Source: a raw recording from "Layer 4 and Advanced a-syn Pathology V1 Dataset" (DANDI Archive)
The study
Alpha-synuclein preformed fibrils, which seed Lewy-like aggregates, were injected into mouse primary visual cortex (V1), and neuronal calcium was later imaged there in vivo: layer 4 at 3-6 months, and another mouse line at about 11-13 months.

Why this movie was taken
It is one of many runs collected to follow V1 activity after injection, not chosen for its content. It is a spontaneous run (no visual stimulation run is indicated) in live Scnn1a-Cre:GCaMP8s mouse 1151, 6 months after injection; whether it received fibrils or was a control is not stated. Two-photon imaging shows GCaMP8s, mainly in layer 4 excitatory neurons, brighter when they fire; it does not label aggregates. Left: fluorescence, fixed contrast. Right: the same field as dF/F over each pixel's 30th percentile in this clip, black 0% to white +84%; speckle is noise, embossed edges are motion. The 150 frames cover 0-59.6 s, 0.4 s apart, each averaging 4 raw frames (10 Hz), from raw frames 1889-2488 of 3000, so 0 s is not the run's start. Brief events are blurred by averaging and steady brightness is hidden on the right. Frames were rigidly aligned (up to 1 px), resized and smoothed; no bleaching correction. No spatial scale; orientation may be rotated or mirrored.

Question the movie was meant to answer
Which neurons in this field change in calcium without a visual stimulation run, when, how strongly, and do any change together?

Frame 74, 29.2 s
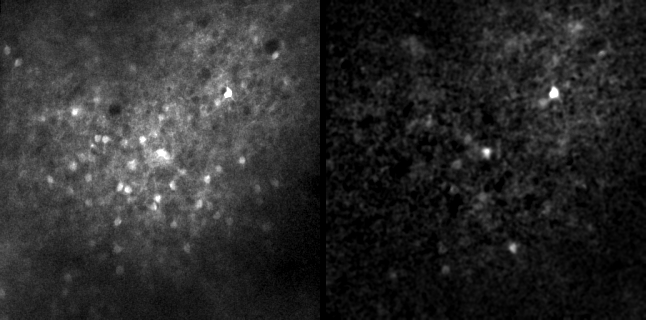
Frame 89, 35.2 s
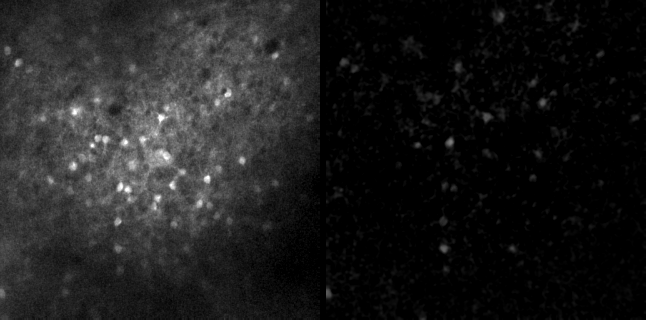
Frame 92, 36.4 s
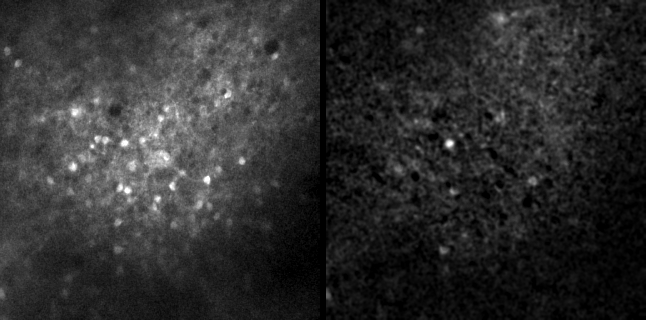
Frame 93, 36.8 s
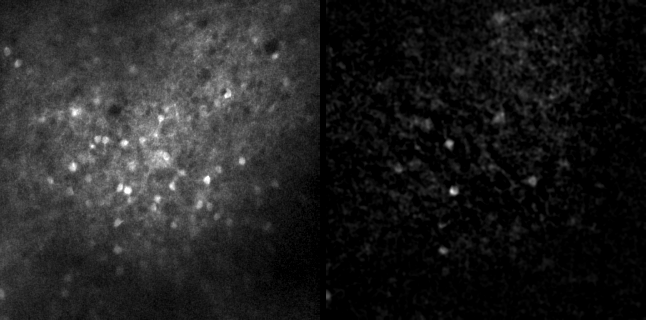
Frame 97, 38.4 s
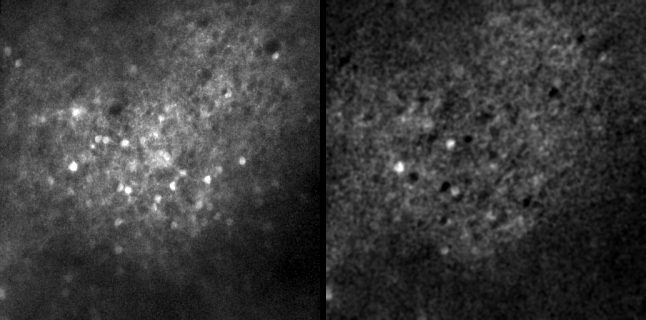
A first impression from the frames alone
A small ensemble of neurons may reappear about 30 s apart. Seen: around 27-32 s the upper-right cell, its touching partner and the central soma are raised together; at 29.2 s a fainter soma just up and left of the central one and a faint spot low in the cluster are also visible. At 58.8-59.6 s somata at what look like the same places are raised again together, while most others are quiet. The notes treat the two episodes separately. Established: recurring coactive groups have been reported in spontaneous cortical activity. Inference: shared recurrent or thalamic drive could recruit the same subset twice. The weaker members are close to haze level, and a return to the same focal depth could reveal the same cells, so two episodes are only suggestive.

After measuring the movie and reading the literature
Three cells brighten together twice, cause unsettled
Three neurons in mouse visual cortex really do brighten together at about 26-34 s and again at 58-60 s, but most of the wider group does not return, and two episodes in one minute cannot tell a recurring group from overlapping slow signals or a focus shift.

Two decisive tests could not be run: recurrence over all 3000 raw frames, and matching to a depth reference. The clip is 600 raw frames, and the second episode runs into its end. So cause is untested; what follows is what can be seen.

The claim is that a handful of layer 4 neurons fired as a group at 27-32 s and again at 58.8-59.6 s. In neuropil-corrected traces from the linearised panel, 3 of 109 somata do this: the upper-right cell, its touching partner and the central cell, each about 30-50% up in both windows against 3-5% noise. They are jointly above 20% only at 26.0-34.4 s and 58.4-59.6 s. Neighbour bleed does not explain it. The rest of the group fails: the soma up-left of centre is often raised, and the bright low cell of each episode is a different cell.

Chance is not clearly beaten. Shared membership is 3 against 1.3-1.6 in shifted traces (p=0.12-0.18), and the number of recurring triples is not significant. Against that, after an abrupt field change near 20-21 s, no triple in 60 shifts shared as many frames as the core three, although over the whole clip shifts did so 53% of the time; and a draw that ignores slow activity gives p=0.0025. Since 22 of the 26 shared frames belong to the first episode, this supports a truly shared first episode more than a recurrence. At a 25% threshold the triple no longer counts as recurring.

Focus is a live rival. At 20-21 s, 17 somata rise and 30 fall together and masked texture changes more than in a fixed-depth surrogate. Whether the end returns to the first episode's depth is undecided: texture resembles it, but a surrogate without depth change does almost equally well (0.043 vs 0.052). Such artefacts are documented in V1 (PMC7318612).

Processing: averaging four frames hides precise timing, so synchrony below 0.4 s is unknown; clipping makes two amplitudes lower bounds; the short excerpt supplies only two episodes. Averaging or display alone would not create localised rises in three cells.

The cells could not be found in 4 opened movies. The record has no analysis. The nearest opened paper, PMC8376248, already shows recurring spontaneous ensembles in mouse visual cortex. Nothing beyond a possible layer 4 instance is left, and fibril status is unknown. Judgement (inference): a real three-cell co-elevation, recurrence as an ensemble unproven, low interest.

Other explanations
1. Focal-depth change (about 25% as main cause). For: near frame 52-54, 17 of 109 somata rise and 30 fall by >10% together, and masked texture drops to r=0.936 against a typical 0.966, more than in a fixed-depth surrogate (0.988 vs 0.991), so a small axial movement there is likely. Texture in episode 2 resembles episode 1 more than mid-clip texture does (0.089 vs -0.011). Regressing out three texture components takes E1-E2 similarity from 0.44 to 0.00. Against: a fixed-depth surrogate gives nearly the same end similarity (0.043 vs 0.052 real) and the same texture-soma coupling (0.90 vs 0.90) (one surrogate realisation), so the metric leaks cell signal and neither proves nor excludes a return in depth. Episode-2 onset is mostly upward, 15 up and 2 down.
2. A subset with real shared drive (about 20%). For: the core pairs correlate 0.65-0.85 after frame 52 and beat shifted triples there. Against: two episodes only, one truncated; set-level tests not significant; a shared depth or state change gives the same pattern.
3. Movement- or arousal-related field-wide drive (about 10%). For: episode-2 onset coincides with a 7% rise in mean brightness and 15 cells going up. Against: no behaviour data; episode 1 has no matching sustained mean rise.
4. Lateral shift (at most 0.55 px), neighbour bleed and display scaling (linearised left panel used) are unlikely.

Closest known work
Nearest: PMC8376248 (opened, passages read): spontaneous ensembles in mouse visual cortex recur within and across sessions. Same kind of claim; differs in layer 2/3, multiplane, 5-min runs, circular-shift significance, no fibrils. What would be left as new is only layer 4 in a fibril-study mouse, with n = 1 movie and two episodes. PMC8643497 (opened): fibril-seeded mice have raised spontaneous activity, and raised pairwise correlation only during whisking; somatosensory layer 2/3, not V1 layer 4. PMC7318612 (opened): axial motion in V1 raises some ROIs and lowers others; synapses, with an anatomical channel absent here. PMC9512619 (opened): fidgets co-vary with up to 47% of excitatory neurons, including Scnn1a layer 4; no behaviour was stored here.

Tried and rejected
(a) Texture regression as proof of a depth artefact: rejected, because the metric couples to soma activity at 0.86-0.96 in all five movies and a fixed-depth surrogate reproduces it. (b) Whole-clip vector correlation p=0.004 as proof of recurrence: rejected, because shifts mix the states before and after frame 52; after it, 0.21, p=0.11. Episode 2 is also about as similar to the frames just before it (0.42) as to episode 1 (0.50). (c) The reader's single low patch: separate somata that do not repeat. (d) Cell matching across runs failed. (e) My first reading, that this exact coactivity is no more than chance, was softened after the family-wise triple test.
Could not be run: recurrence over the 2400 raw frames outside the clip, depth matching to a z-stack, behaviour regression. Positive check: the ROI pipeline recovers the visible core coactivation and the frame-52 change.

